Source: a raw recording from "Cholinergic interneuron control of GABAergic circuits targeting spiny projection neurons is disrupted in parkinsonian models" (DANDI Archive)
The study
The authors ask how striatal cholinergic interneurons, which release acetylcholine, act on the GABAergic interneurons that regulate spiny projection neurons, comparing healthy mice with Parkinson's disease models.

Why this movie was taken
It is one of many repeated trials collected to measure electrically evoked acetylcholine release in control and model mice. This is a control C57BL/6 male (mouse 1 of its group, slice 2, field 3, trial 2); no drug is named for this trial. A live 280 µm sagittal striatal slice expressing GRAB-ACh3.0, a membrane sensor that brightens on binding extracellular acetylcholine, is imaged by two-photon at 920 nm. Left: fluorescence, fixed linear contrast. Right: dF/F against the 3 s before the pulse, -20% (black) to +150% (white). The disc is 50 µm across (0.13 µm raw pixels, enlarged 3x); corners and central dot are unscanned. The 236 frames cover 0 to 12.07 s, about 51 ms apart. A single electrical pulse is logged at 4.95 s, from a bipolar electrode outside the field. Frames are smoothed in space and over 3 frames in time; fine flicker is photon noise. Motion and bleaching are uncorrected. No structures are labelled.

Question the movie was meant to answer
Does sensor fluorescence change around the pulse in this field, and if so, when, where, how much and for how long?

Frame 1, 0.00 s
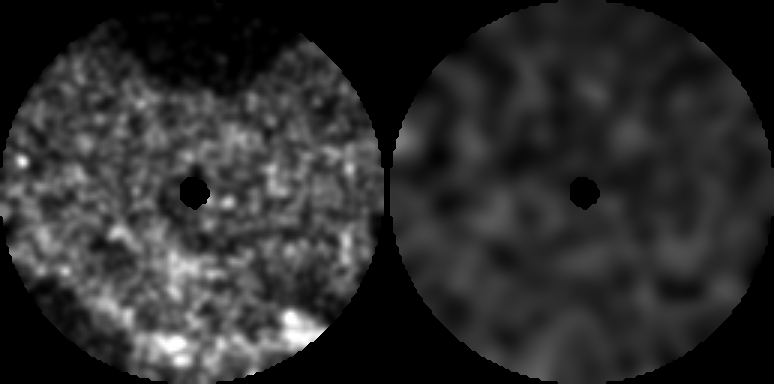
The striatal neuropil here is at rest, before the pulse, with no organised acetylcholine signal. Its sensor, GRAB-ACh3.0, sits in cell membranes facing the extracellular space, so the fine mottled fluorescence probably comes from densely packed dendrites, axons and spines too thin to resolve. The large dark gap at one edge and the smaller ones near the opposite edge lack sensor membrane; they may be unlabelled cell bodies, myelinated fibre bundles or vessels. The brightest patches probably hold more sensor or membrane, and raw brightness alone does not mean more acetylcholine.

From other work, cholinergic interneurons are a small fraction of striatal neurons, but their axons branch densely and they fire spontaneously at about 3 to 10 Hz in vitro [PMC8878708]. Acetylcholine leaves their varicosities, acts on nicotinic and muscarinic receptors, including nicotinic receptors on GABAergic interneurons, and is rapidly broken down by acetylcholinesterase. A single electrical pulse should excite these axons directly, and perhaps also through other fibres, so the sensor tests how much acetylcholine escapes and how long it lasts in a control mouse.

At this moment the whole neuropil averages about 9% above the later reference level. One frame cannot say whether that reflects freshly illuminated sensor or higher tonic acetylcholine. The scattered patches on top of it are best explained by photon noise.

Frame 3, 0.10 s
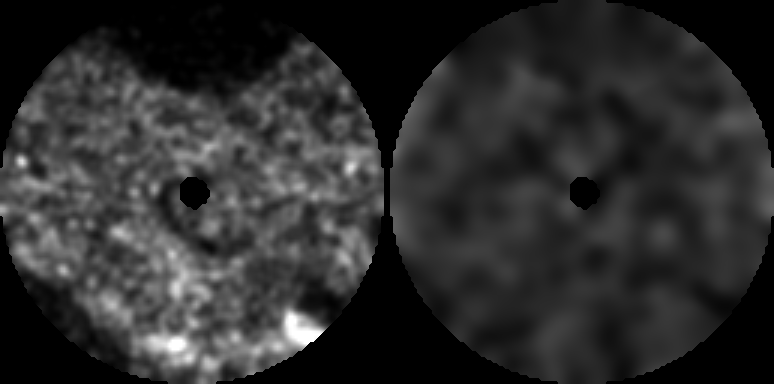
The striatal neuropil stays at rest over this tenth of a second, nearly five seconds before the pulse, with no release event that stands out from noise. The faint dF/F patches fade and reappear elsewhere between frames. In other work, GRAB-ACh3.0 takes a few hundred milliseconds or longer to dim after acetylcholine is removed, so patches lost within about 50 ms are unlikely to be bound transmitter clearing. One weak spot beside the centre lasts two frames, but neighbouring frames share data through the smoothing, so it is not evidence of a release site.

This does not mean the cholinergic axons are silent. Their interneurons typically fire only a few times per second in slices, so a tenth of a second could miss a spike, and small asynchronous release could hide in the noise.

A thin, curved, sensor-poor band beside the centre is now clearer, probably the border of a cell body or process within the neuropil.

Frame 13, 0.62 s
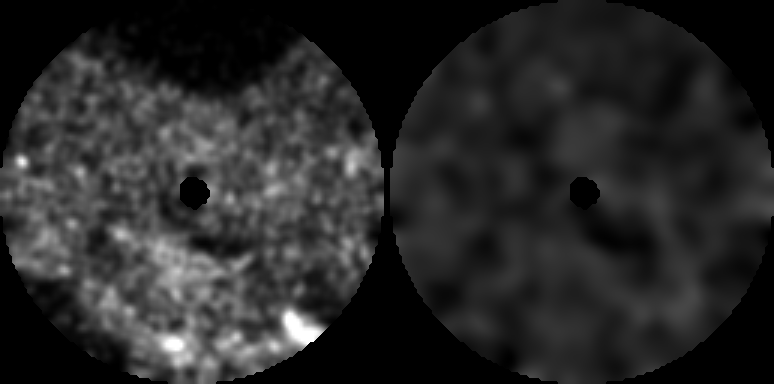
The striatal neuropil remains at rest for another half second, with no coordinated acetylcholine release, but its fluorescence falls across the whole field. Mean dF/F drops from about 9% to 4%, in the brightest patches as well as in ordinary neuropil. Other control fields lose a similar amount in their first second, so a fast start-up loss of sensor fluorescence under the laser is a better explanation than falling tonic acetylcholine, which this trial alone cannot exclude. A small local rise at the tissue edge near 0.36 s is gone in the next frames, too brief for this sensor's usual slow decline after release.

The dip beside the centre at 0.62 s overlies the curved, sensor-poor band. Baseline fluorescence is low there, so photon noise is likelier than a local loss of acetylcholine. The band recurs in several frames, so it is probably a real cell or process border.

At a few spikes per second, a cholinergic interneuron would probably fire at least once in this window. If axons here did so, their release was too sparse, asynchronous or quickly hydrolysed to stand out.

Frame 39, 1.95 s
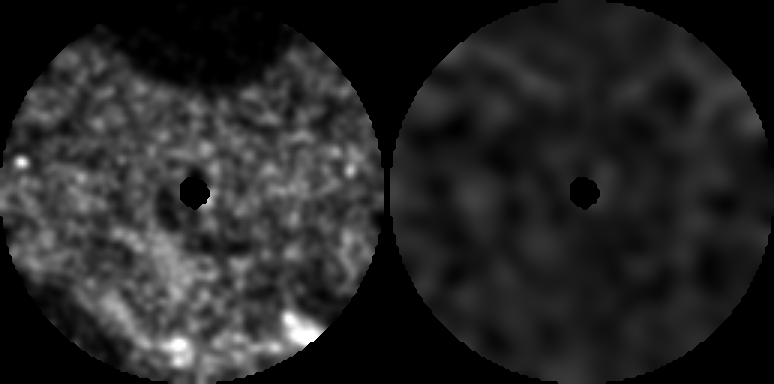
The striatal neuropil stays at rest for another 1.3 s, with no acetylcholine rise that spreads or is shared across the field. Weak dF/F patches keep changing place: one near the tissue edge at 1.08 s has gone by 1.28 s, and those at 1.95 s do not continue earlier ones. The dip beside the centre had also gone by 0.82 s, which favours noise over a local loss of transmitter. The sensor-poor crescent itself persists, so it probably marks a real cell or process.

Mean dF/F keeps falling, from about 4% to near zero, but more slowly than in the first half second. This flattening curve fits bleaching or light adaptation of the sensor better than a change in release, though falling tonic acetylcholine would look the same. Several spontaneous spikes per cholinergic interneuron would be expected over this time, yet no synchronous release stands out. Acetylcholinesterase and unsynchronised firing probably keep any such release below detection, leaving a slowly sagging background for judging the pulse response.

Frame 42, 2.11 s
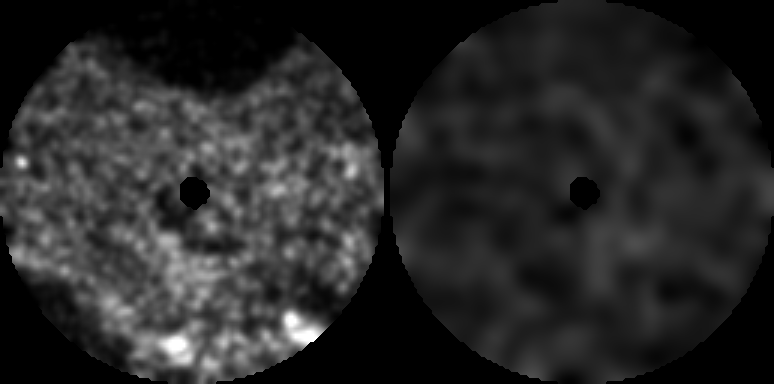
The striatal neuropil is still at rest, with no acetylcholine release that stands out clearly from noise over these 0.16 s. A weak dF/F dip near the outer tissue edge lasts from 1.95 to 2.05 s and has largely gone by 2.11 s, while a faint rise appears below the centre at 2.05 to 2.11 s. The field mean also lifts by about 3% in those two frames. It is uneven across the field, and the smoothing links neighbouring frames, so it is weak evidence at best for a small spontaneous release.

The tissue has now entered the 3 s window that defines zero dF/F. Steady tonic acetylcholine from spontaneously firing interneurons is therefore built into the reference and cannot appear as a rise; only departures from that level can. The small size of the shared change here argues against a large synchronous burst or pause in release, but says nothing about how high the tonic level is.

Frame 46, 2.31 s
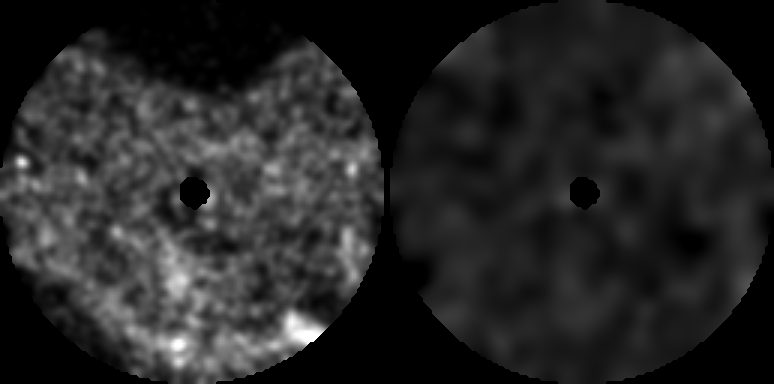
The striatal neuropil remains at rest over these 0.2 s, with no acetylcholine release that spreads or lasts. The small lift of about 3% in the field mean at 2.11 s settles to near zero by 2.31 s. The faint rise below the centre lasts until 2.16 s and has mostly faded by 2.21 s, while a weak rise at the tissue edge at 2.16 s also fades over the next frames. All are too small and brief to identify release from cholinergic varicosities.

The sensor-poor crescent beside the centre is less distinct by 2.31 s, and one of the brightest membrane patches looks smaller. A dF/F dip also appears from about 2.21 s along the border of a sensor-poor gap. The tissue shows no measurable sideways shift here, so photon noise in dim, high-contrast borders probably explains these better than a local fall in acetylcholine; a small focus change cannot be excluded. Spontaneous release, if present, is still unresolved against the tonic level.

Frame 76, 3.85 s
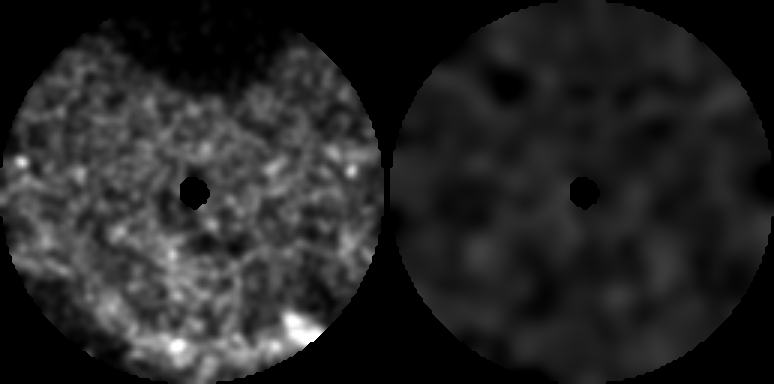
The striatal neuropil stays at rest over these 1.5 s, with no acetylcholine rise that is shared across the field or persists at one place. Weak dF/F highs, such as one toward the tissue edge at 3.08 s and one near the centre at 3.60 s, are gone about a quarter of a second later, and the dips change place too. These views are about 0.26 s apart, so a small, brief release could be missed, but a large synchronous one should leave a decaying signal in at least one of them.

The sensor-poor crescent is distinct again by 2.57 s and the brightest membrane patches keep their places, so its fading at 2.31 s was more likely photon noise than a lasting shift of slice or focus.

Cholinergic interneurons are probably still firing out of step, with acetylcholinesterase limiting build-up, though this recording cannot show their spikes. With about 1.1 s left before the pulse, the reference is stable.

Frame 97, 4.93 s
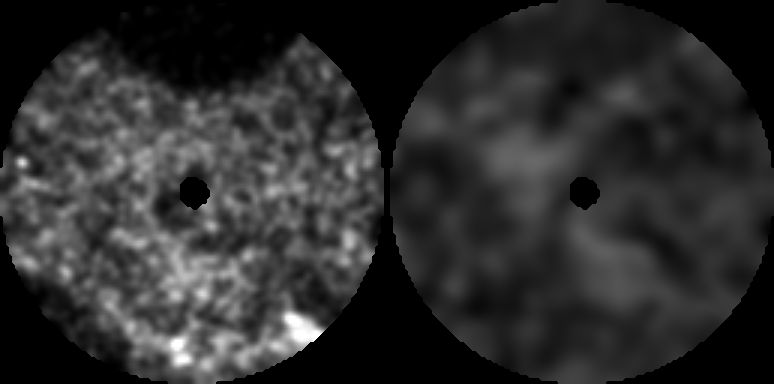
The striatal neuropil stays at rest until 4.83 s, then shows its first broad sensor rise, probably the start of acetylcholine release evoked by the pulse. The neuropil around the centre lifts faintly at 4.88 s, and by 4.93 s mean dF/F is about 10%, reaching roughly 30 to 45% in two broad regions, one between the centre and the large sensor-poor gap and one across the centre toward the brightest membrane patch.

Both frames are labelled before the logged pulse at 4.95 s, but the three-frame smoothing carries later signal backwards and the scan of the 4.93 s frame may span the pulse. This is therefore not evidence of release before stimulation. At 4.93 s the signal averages about 21% near the centre but only 6 to 7% at the rim. Other fields of this study show the same centre-first onset, as expected if the rim is scanned earlier in each frame, so this order probably does not show acetylcholine spreading outward.

The pulse probably fires many cholinergic axons together, so their varicosities briefly outpace acetylcholinesterase. The patchiness could reflect uneven release, but scan timing and noise shape it here, so release sites cannot yet be mapped.

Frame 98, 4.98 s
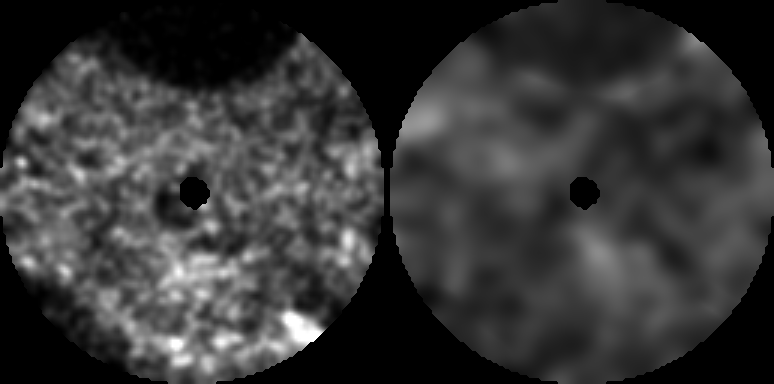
The neuropil's acetylcholine signal is now growing, about 30 ms after the logged pulse, so the early rise at 4.93 s was probably the leading edge of evoked release rather than noise. Mean dF/F has doubled to about 21%, now equal from the centre to the rim, and about four fifths of the neuropil is more than 10% above the reference. The region below the centre strengthens to roughly 70% dF/F in its brightest part, and a new high of about 80% appears at the tissue edge. Raw fluorescence in the core of the large sensor-poor gap does not rise, which argues against light simply added across the field; its dF/F alone would be weak evidence, because dim areas are damped.

Cholinergic axons recruited together by the pulse are probably still raising acetylcholine faster than acetylcholinesterase removes it. The sensor also lags the transmitter, typically taking tens of milliseconds or more to brighten in other work, so release itself may already be over. Some neuropil remains close to baseline, perhaps from uneven varicosities or sensor, but photon noise is still large enough that these highs cannot be called release sites.

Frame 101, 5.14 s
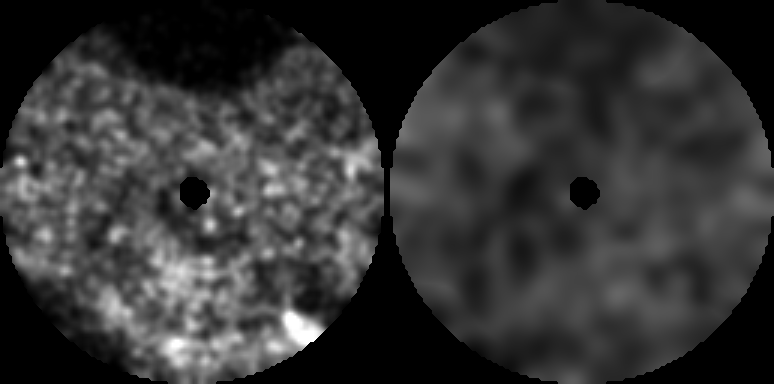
The neuropil's acetylcholine signal peaks and turns down here. Mean dF/F is highest at 5.03 s, about 25%, then falls to about 18% by 5.14 s, when most of the neuropil sits between 5 and 33%. The local highs peak at the same time: the tissue edge reaches roughly 95% and the region below the centre about 80%, and both fall to about 50% by 5.14 s. The rim peaks one frame after the centre, but the same order appears in other fields, so scan timing probably explains it better than spread of transmitter.

Cholinergic axons have probably finished their brief synchronous release, leaving acetylcholinesterase and diffusion to clear the transmitter while sensor-bound acetylcholine sustains the broad signal. The response is about twice as uneven from place to place as the resting tissue, so photon noise inflates the highs but does not account for all of the patchiness. Uneven varicosities or sensor are the likely reason. The tissue does not measurably shift sideways, though a small focus change could add to local differences. The shared rise remains better evidence of release than any single patch.

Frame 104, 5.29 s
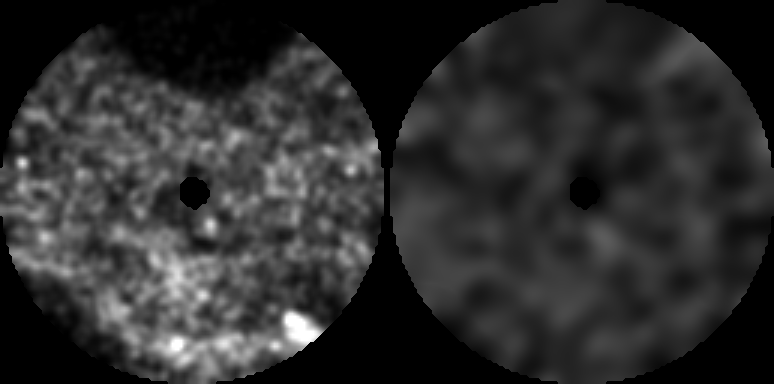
The neuropil's evoked acetylcholine signal is now in decline, about a third of a second after the pulse. Mean dF/F falls from about 19% at 5.14 s to 10% at 5.29 s, so the signal has lost more than half its peak, with some patches back near baseline. Because the loss is shared over the whole field, it is better evidence of clearance than the fading of any single high. In other striatal slices, inhibiting acetylcholinesterase prolongs the evoked GRAB-ACh3.0 signal [PMC13449880], so hydrolysis normally helps set this slope. Acetylcholine leaving the sensor probably adds to it, and the movie cannot separate the two.

A small high of about 35 to 40% beside the centre holds until 5.29 s, over a membrane spot that has been bright since 4.98 s. Because it has stayed bright since the evoked rise, slow local clearance or sustained release fits it better than a fresh event, but a single small spot picked from a noisy field remains weak evidence. No second broad rise appears, which argues against strong synchronous rebound firing of the cholinergic interneurons so far.

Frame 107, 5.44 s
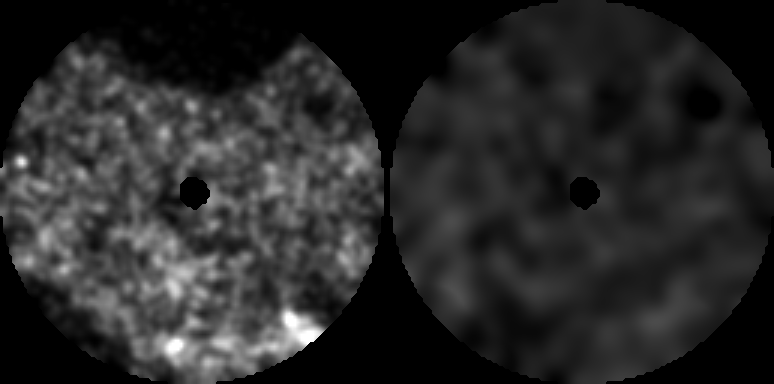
The neuropil's evoked acetylcholine signal keeps fading and is close to baseline over much of the field by 5.44 s, about half a second after the pulse. Mean dF/F falls from 10% to about 4%; most areas sit at roughly -5 to 15%, with weak remnants of about 25 to 30% near the tissue edge that are hard to separate from noise. The decline is gradual and widespread, as expected if acetylcholinesterase has cleared most of the free transmitter and the sensor is releasing its last bound acetylcholine.

The small high beside the centre fades by 5.39 s together with its bright membrane spot, ending with the rest of the response rather than continuing as a separate release. A dip to about -20% or lower opens from 5.39 s where a sensor-poor patch becomes distinct; such a local loss in dim tissue more likely reflects noise than acetylcholine falling below its tonic level. A pause in cholinergic firing would probably lower the signal more widely, and no such shared undershoot is visible.

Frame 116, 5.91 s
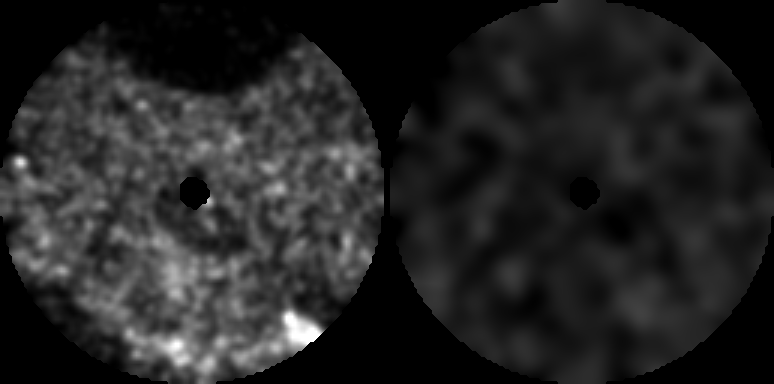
The neuropil's evoked acetylcholine signal finishes fading here, returning to its pre-pulse level about 0.8 to 1 s after stimulation. Much of the field still sits slightly above zero dF/F at 5.44 to 5.60 s, then settles to about zero by 5.75 to 5.91 s, with only weak, shifting patches like those before the pulse. The last stage is slow compared with the rise, as expected if acetylcholinesterase cleared free transmitter early and the remaining signal was mostly acetylcholine leaving the sensor; bleaching could make the return look slightly faster.

A dip beside the centre deepens to about -20% at 5.65 to 5.75 s and is mostly gone by 5.86 s. It overlies the sensor-poor crescent, which is distinct again, so slight movement or noise in dim tissue explains it better than a local acetylcholine loss. The earlier dip near the outer edge has also gone. No shared undershoot stands out, so a pause in cholinergic firing, if there is one, is too weak to resolve.

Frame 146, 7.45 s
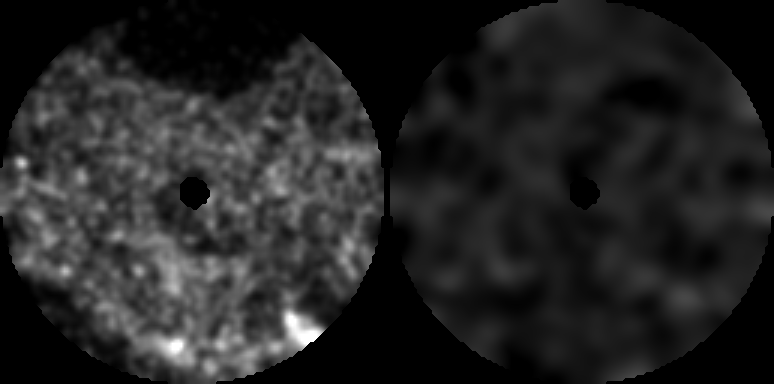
The striatal neuropil shows no second wave of acetylcholine release from about 1 to 2.5 s after the pulse, so the evoked signal has ended. Mean dF/F settles about 2% below the reference, shared across the field, and weak highs and lows keep changing place as they did before stimulation. The pre-pulse signal was already falling slowly, and continuing that slope would put the neuropil at about this level or lower, so gradual bleaching explains the sag without a fall in acetylcholine.

The strongest high, about 35 to 40% near the tissue edge beside the large sensor-poor gap at 7.19 s, is absent 0.26 s earlier and later. Release from a few varicosities is possible, but photon noise in this border tissue is more likely. A dip along the gap's border at 7.45 s could likewise come from noise.

In other work, cholinergic interneurons can pause and then rebound after strong excitation; here no undershoot or rise stands out beyond the drift. They have probably resumed unsynchronised firing, with acetylcholinesterase holding acetylcholine near its tonic level, though a weak pause could be hidden by noise or mixed with bleaching.

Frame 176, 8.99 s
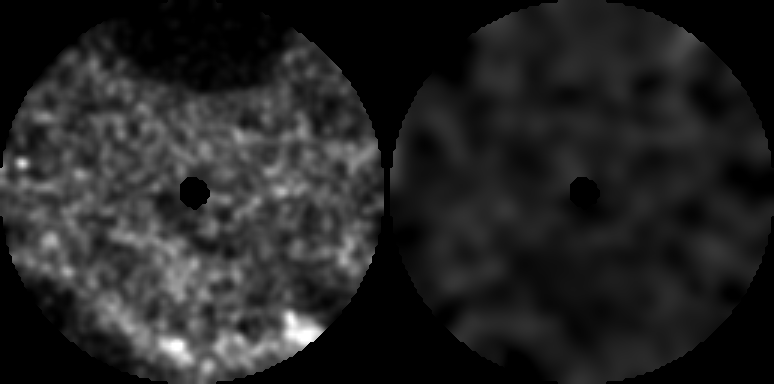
The striatal neuropil keeps its post-response level from 2.5 to 4 s after the pulse, with no late acetylcholine wave and no growing undershoot. Mean dF/F holds about 2% below the reference, in line with slow bleaching, and the weak highs do not stay in place or spread. The single pulse therefore left no resolvable after-effect on acetylcholine here. Cholinergic interneurons are probably firing out of step again, with acetylcholinesterase holding the transmitter near its tonic level.

The clearest departure is a dip to about -20% or lower at 8.73 s, to one side of the centre, absent 0.26 s earlier and later. A local loss of acetylcholine that deep should also show a slow sensor response, so photon noise is more likely. Low values also recur along the dim tissue border beside the large sensor-poor gap from 8.47 to 8.99 s. The tissue does not measurably shift sideways, so noise in a dim border is the simplest explanation, with slight focus drift possible; the shared sag is far smaller than these local lows.

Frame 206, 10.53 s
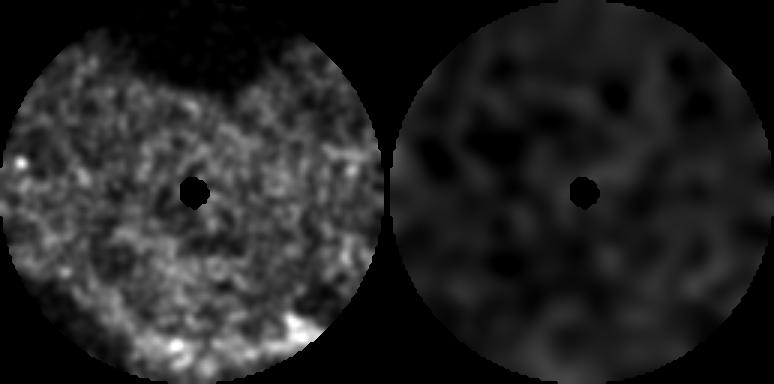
The striatal neuropil shows no late acetylcholine release that spreads or lasts from about 4 to 5.6 s after the pulse. Mean dF/F averages about 3% below the reference, a slow shared sag that fits bleaching; one dip to about -5% near 9.3 s recovers within about 0.15 s, probably too brief to be a pause in release seen through this sensor. A weak high of about 20 to 25% between the outer tissue edge and the large sensor-poor gap at 9.50 s is gone by the next view, and dips beside the centre at 9.50 and 10.02 s again overlie the dim crescent.

At 10.53 s several separate dips reach about -20% between the centre and the gap, but intervening neuropil stays near the rest of the field. A pause in cholinergic firing should lower acetylcholine more evenly, because many axons overlap here. Photon noise on a slightly bleached signal is therefore the likelier cause. Unsynchronised firing, balanced by acetylcholinesterase, probably continues to hold tonic acetylcholine steady, though this relative signal cannot show its absolute level.

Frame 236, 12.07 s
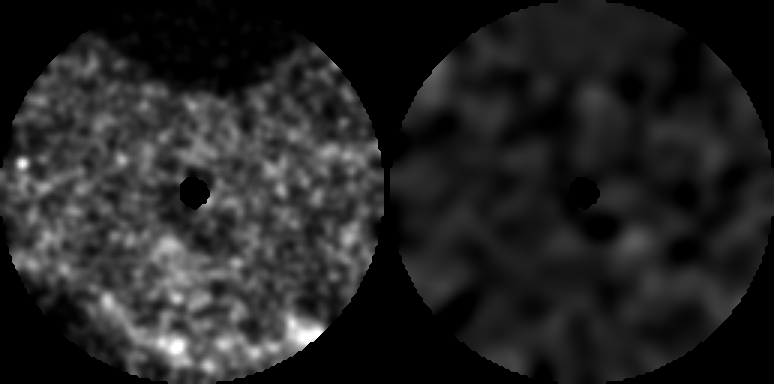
The striatal neuropil stays at its slowly sagging resting level to the end of the recording, about 7 s after the pulse, with no late acetylcholine release that spreads or lasts. Mean dF/F ends about 3% below the reference, as expected from slow bleaching. The dips at 10.53 s between the centre and the large sensor-poor gap are mostly gone or moved by 11.30 s, which favours noise over a pause in cholinergic firing. Slightly stronger highs and lows at 12.07 s appear in separate spots, probably because the last frame has fewer neighbours to smooth with.

Over the whole trial, the one convincing event is a broad rise starting around the pulse, peaking at a mean of about 25% at 5.03 s with uneven local highs, halving in roughly 0.2 s and fading within about 0.8 to 1 s. Synchronous release from cholinergic axons, then hydrolysis by acetylcholinesterase and unbinding from the sensor, probably explains it. Tonic firing presumably continues afterwards, but one trial without a receptor or sodium-channel blocker cannot prove the mechanism or map release sites.

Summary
Striatal cholinergic interneurons release acetylcholine from densely branched axons, and acetylcholinesterase rapidly removes it. GRAB-ACh3.0 on surrounding membranes reports the balance, relative to the tonic level built into the baseline. From 0 to 4.83 s no release stood out; the whole neuropil fell from about 9% above the reference to zero in the first 2 s, probably a start-up loss of sensor fluorescence that other control fields share, and then varied by only a few percent. A broad rise began around the logged pulse, with mean dF/F about 10% at 4.93 s and 21% at 4.98 s, peaking near 25% at 5.03 s. The pulse probably fired many cholinergic axons together, briefly outpacing hydrolysis. The mean then declined to about 18% at 5.14 s, 10% at 5.29 s and 4% at 5.44 s, reaching baseline by 5.75 to 5.91 s. This decline probably combines transmitter clearance with unbinding from the sensor. Afterwards the field sagged slowly to about -3%, along the pre-pulse drift, with no second wave or undershoot beyond it through 12.07 s.

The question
Yes: sensor fluorescence rises transiently around the pulse. When: from 4.93 to 4.98 s, peaking at 5.03 s. How much: about 25% averaged over the neuropil, far above the roughly 1% scatter of the resting field mean, with local highs of 80 to 95% that noise inflates. How long: half the peak is lost in roughly 0.2 s, and the rest within about 0.8 to 1 s of the pulse. Where: across most of the neuropil, unevenly. Smoothing and scan timing prevent an exact onset, so the 4.93 s frame does not show release before the pulse, and the centre-first order of the onset does not show spread. One trial without blockers cannot establish mechanism or release sites.

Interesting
1. The rise was patchy, strongest at the tissue edge and below the centre. Its variation from place to place was about twice that of the resting tissue, so noise alone does not explain it, though scan order shaped the earliest frames. Varicosities or sensor might be unevenly distributed; confidence is moderate that the patchiness is real, low for any single patch. Averaging repeated trials of this field, then staining for cholinergic axons, would show whether the patches recur and match varicosities.

2. No undershoot or rebound followed the rise beyond the slow drift. One pulse may not have produced a strong, shared pause in cholinergic firing, or residual bound sensor, noise and bleaching may have hidden it. Confidence is moderate that no large change occurred, low that firing never paused. Cell-attached recording during imaging would test this.

3. The core of the large sensor-poor gap gained no clear raw fluorescence while the surrounding neuropil rose. This argues, with moderate confidence, against light simply added across the field, but the gap is too dim, and its dF/F too damped, to exclude a proportional change in brightness. The gap's identity (cell body, fibre bundle or vessel) is unknown. Structural dyes or a z-stack could identify it, and a mutant sensor that cannot bind acetylcholine, or a muscarinic antagonist that blocks the sensor, should abolish the neuropil rise.

